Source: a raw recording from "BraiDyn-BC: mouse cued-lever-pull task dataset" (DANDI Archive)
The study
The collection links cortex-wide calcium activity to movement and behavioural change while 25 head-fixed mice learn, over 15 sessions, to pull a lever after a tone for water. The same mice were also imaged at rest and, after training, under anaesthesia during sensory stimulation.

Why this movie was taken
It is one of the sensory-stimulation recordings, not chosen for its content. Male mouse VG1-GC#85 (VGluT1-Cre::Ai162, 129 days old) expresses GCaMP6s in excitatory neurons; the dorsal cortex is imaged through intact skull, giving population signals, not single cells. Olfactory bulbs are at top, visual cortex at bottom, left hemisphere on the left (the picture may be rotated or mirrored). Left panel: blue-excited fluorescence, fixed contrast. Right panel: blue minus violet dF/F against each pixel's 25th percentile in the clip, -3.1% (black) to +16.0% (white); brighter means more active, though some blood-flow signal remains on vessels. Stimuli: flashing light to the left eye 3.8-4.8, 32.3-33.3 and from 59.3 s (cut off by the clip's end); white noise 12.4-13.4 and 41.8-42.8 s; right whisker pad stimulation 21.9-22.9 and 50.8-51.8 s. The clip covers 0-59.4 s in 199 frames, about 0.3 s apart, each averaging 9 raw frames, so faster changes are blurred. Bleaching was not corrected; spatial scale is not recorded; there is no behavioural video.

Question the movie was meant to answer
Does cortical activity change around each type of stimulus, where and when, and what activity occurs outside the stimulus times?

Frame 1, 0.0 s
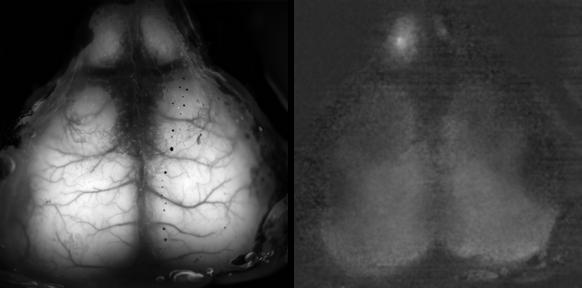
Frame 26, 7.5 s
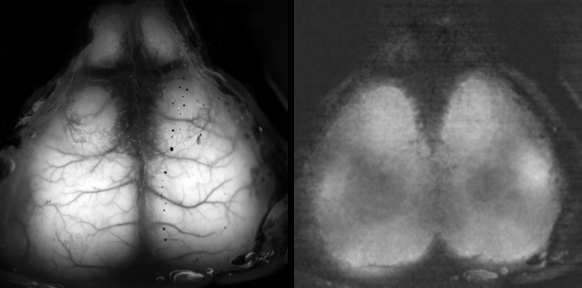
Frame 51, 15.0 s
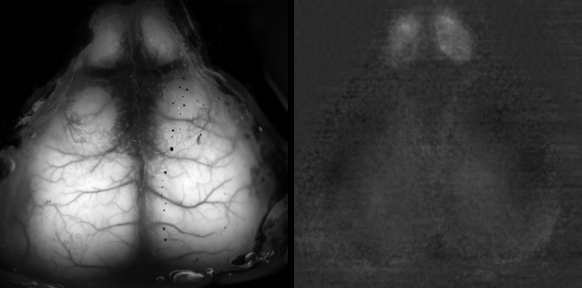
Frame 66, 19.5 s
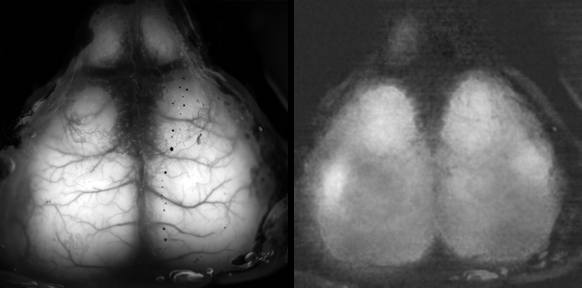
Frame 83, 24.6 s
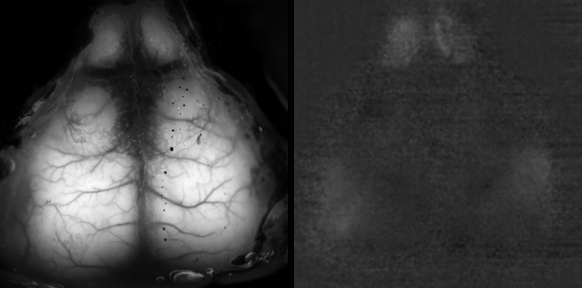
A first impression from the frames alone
The dominant olfactory bulb appears to switch sides over roughly ten seconds or more. Seen: the left bulb dominates at 0-4.8 s, the right at 11.7-13.5 s, the left at 19.5-21.9 s while the right is dark, and the right at 32.1-40.5 s while the left is partly below baseline. The left leads again at 52.5 s after the right was dark at 49.2-51.3 s, and the right is active at 57.6-59.4 s while the left is dark. Both are active at times (15.0, 24.6, 44.4 s). Inference: slow reciprocal alternation, perhaps from unequal airflow, interbulbar inhibition through the anterior commissure and olfactory nuclei, or opposite blood-volume changes. The known nasal cycle is generally much slower, so it is not an obvious explanation. Aliased breathing could also create slow apparent swings at this frame interval. The notes record independence, not alternation.

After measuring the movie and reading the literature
Two olfactory bulbs drifted apart in one clip
In one minute of recording from one anaesthetised mouse, slow activity in the left and right olfactory bulbs was not shared, so the brighter side changed five times, although a faster rhythm stayed common to both; in five other clips, two of them of the same mouse awake, the bulbs moved together.

The decisive tests could not be run: no airflow or breathing record, no violet panel, no raw frame rate and no other minute of this session. What follows is one clip of one animal, 1 of 6 movies and 1 of 3 under anaesthesia.

In five comparison clips the two olfactory bulbs share their slow activity, with correlations of 0.82 to 0.96; two of those clips are the same mouse awake. Here they do not. The left leads, then right, left, right, left and right, with changes at 9.0, 17.4, 27.6, 47.7 and 54.9 s and peak differences of about 4% dF/F, while left and right cortex correlate at 0.99.

Processing does not explain it. Each pixel is scaled to its own 25th percentile in the clip, which could set the crossing times, but five baselines give the same five changes, and detrending also gives five at shifted times. The uncorrected blue panel agrees, slope near 1; residual shifts are below a tenth of a pixel. Nine-frame averaging nearly removes the breathing rates that could alias to these slow swings (inference). Excerpting remains the weak point: one minute holds few cycles, so a chance stretch of a longer recording is possible.

The reader's inference of reciprocal alternation is not supported. Correlation is mildly negative, p 0.09 to 0.41, and independent surrogates change sides a median of seven times against five seen. Simulation sets the limits: a true correlation of 0.5 or more, or -0.7 or less, does not give this result, but zero and -0.3 both do. So the bulbs lost their shared slow signal; whether they also weakly oppose each other is undecided.

The loss is confined to slow frequencies. Between 0.015 and 0.4 Hz the bands give -0.21 to 0.00; at 1.3 to 1.67 Hz the bulbs correlate at 0.95, as in the other movies. That rhythm barely correlates with cortex and is probably breathing, unverified.

Two findings temper this. Two comparison clips loosen briefly, to 0.22 and 0.48 over 20 s, so coupling may vary by degree. Two other anaesthetised mice stayed coupled, so anaesthesia alone is not the cause.

Cause is untested. Unequal nasal passages could act on each bulb separately, since flow rate changes spontaneous firing in rats; the fast rhythm's side ratio did not follow dominance, a weak test. Central or intrinsic drive is about as likely, as slow unit oscillations mostly survive nerve block. The nearest study opened used bulb seeds in similar imaging, but the passages read give no bulb result.

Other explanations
1. Reciprocal alternation by interbulbar inhibition. For: r -0.19 to -0.36 when smoothed. Against: p 0.09-0.41, fewer changes than independent surrogates, joint rises. Strong opposition (-0.7) excluded, -0.3 not. About 20%.
2. Unequal nostril airflow, mucus or nasal swelling. For: in rats low flow lowered spontaneous mitral/tufted firing, 41 to 24 Hz. Against: L/R amplitude ratio of the fast rhythm stayed 0.94-1.10 and did not follow dominance (r 0.22), but slow respiratory LFP was insensitive to flow rate in that study, so the test is weak. About 45% as cause.
3. Opposite blood volume. Against: corrected/blue slope 0.93-1.04. Slopes are lower in some comparison clips (0.25 and 0.42 in mouse 61; 0.58-0.72 in mouse 117 and mouse 85 rest), so part of the uncorrected signal there may be blood or damping; their corrected bulbs still correlate. Under 8%.
4. Aliased breathing. Inference: to appear below 0.1 Hz it must be near 3.33 Hz, which nine-frame averaging passes at about 3%. Under 3%. The 1.3-1.67 Hz rhythm may itself be aliased and its breathing origin is unverified.
5. Stimuli. Repeats disagree, except small rises in both bulbs after whisker stimulation in 2 of 2 (0.3-1.1%). About 5%.
6. Lagged coupling, left leading right by about 11 s: r 0.60, p 0.12 against surrogates over all lags.

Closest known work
Nearest opened: PMC5648115 (passages), wide-field GCaMP6 connectivity in anaesthetised and awake mice, with left and right olfactory bulb seeds. Same method and comparison of states; the passages read report homotopic correlation for cortical seeds and no bulb result, and its figures were not seen, so it may show bulb coupling. Left as new: two main bulbs losing shared slow activity while a fast rhythm stays shared.
PMC3166066 (passages): a few rat bulb units oscillate over several minutes, mostly surviving nerve block; no bilateral comparison seen.
PMC3027679 (passages): nasal flow changes spontaneous firing in anaesthetised rats; imposed flow.
PMC7244196 (passages): infra-slow calcium rhythms in the accessory bulb; different structure and microcircuit-specific.
PMC4080262 (passages): odour-evoked feedback to both bulbs; not slow alternation.
PMC5289996 (passages): medetomidine weakens intercortical fMRI coupling; no bulb in matched passages.
PMC5053491 (abstract only): human nasal cycle.

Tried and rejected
Reciprocity tests: none reached significance. Lagged coupling: p 0.12. Fast-rhythm amplitude as nostril-flow proxy: no relation, weak test. Violet reconstruction of a check: discarded, offset error. Ten searches, open-access titles and abstracts only: no report of decoupled or side-switching slow bulb activity. Not possible here: rest of the session, raw frame rate, violet channel, airflow, naris block.

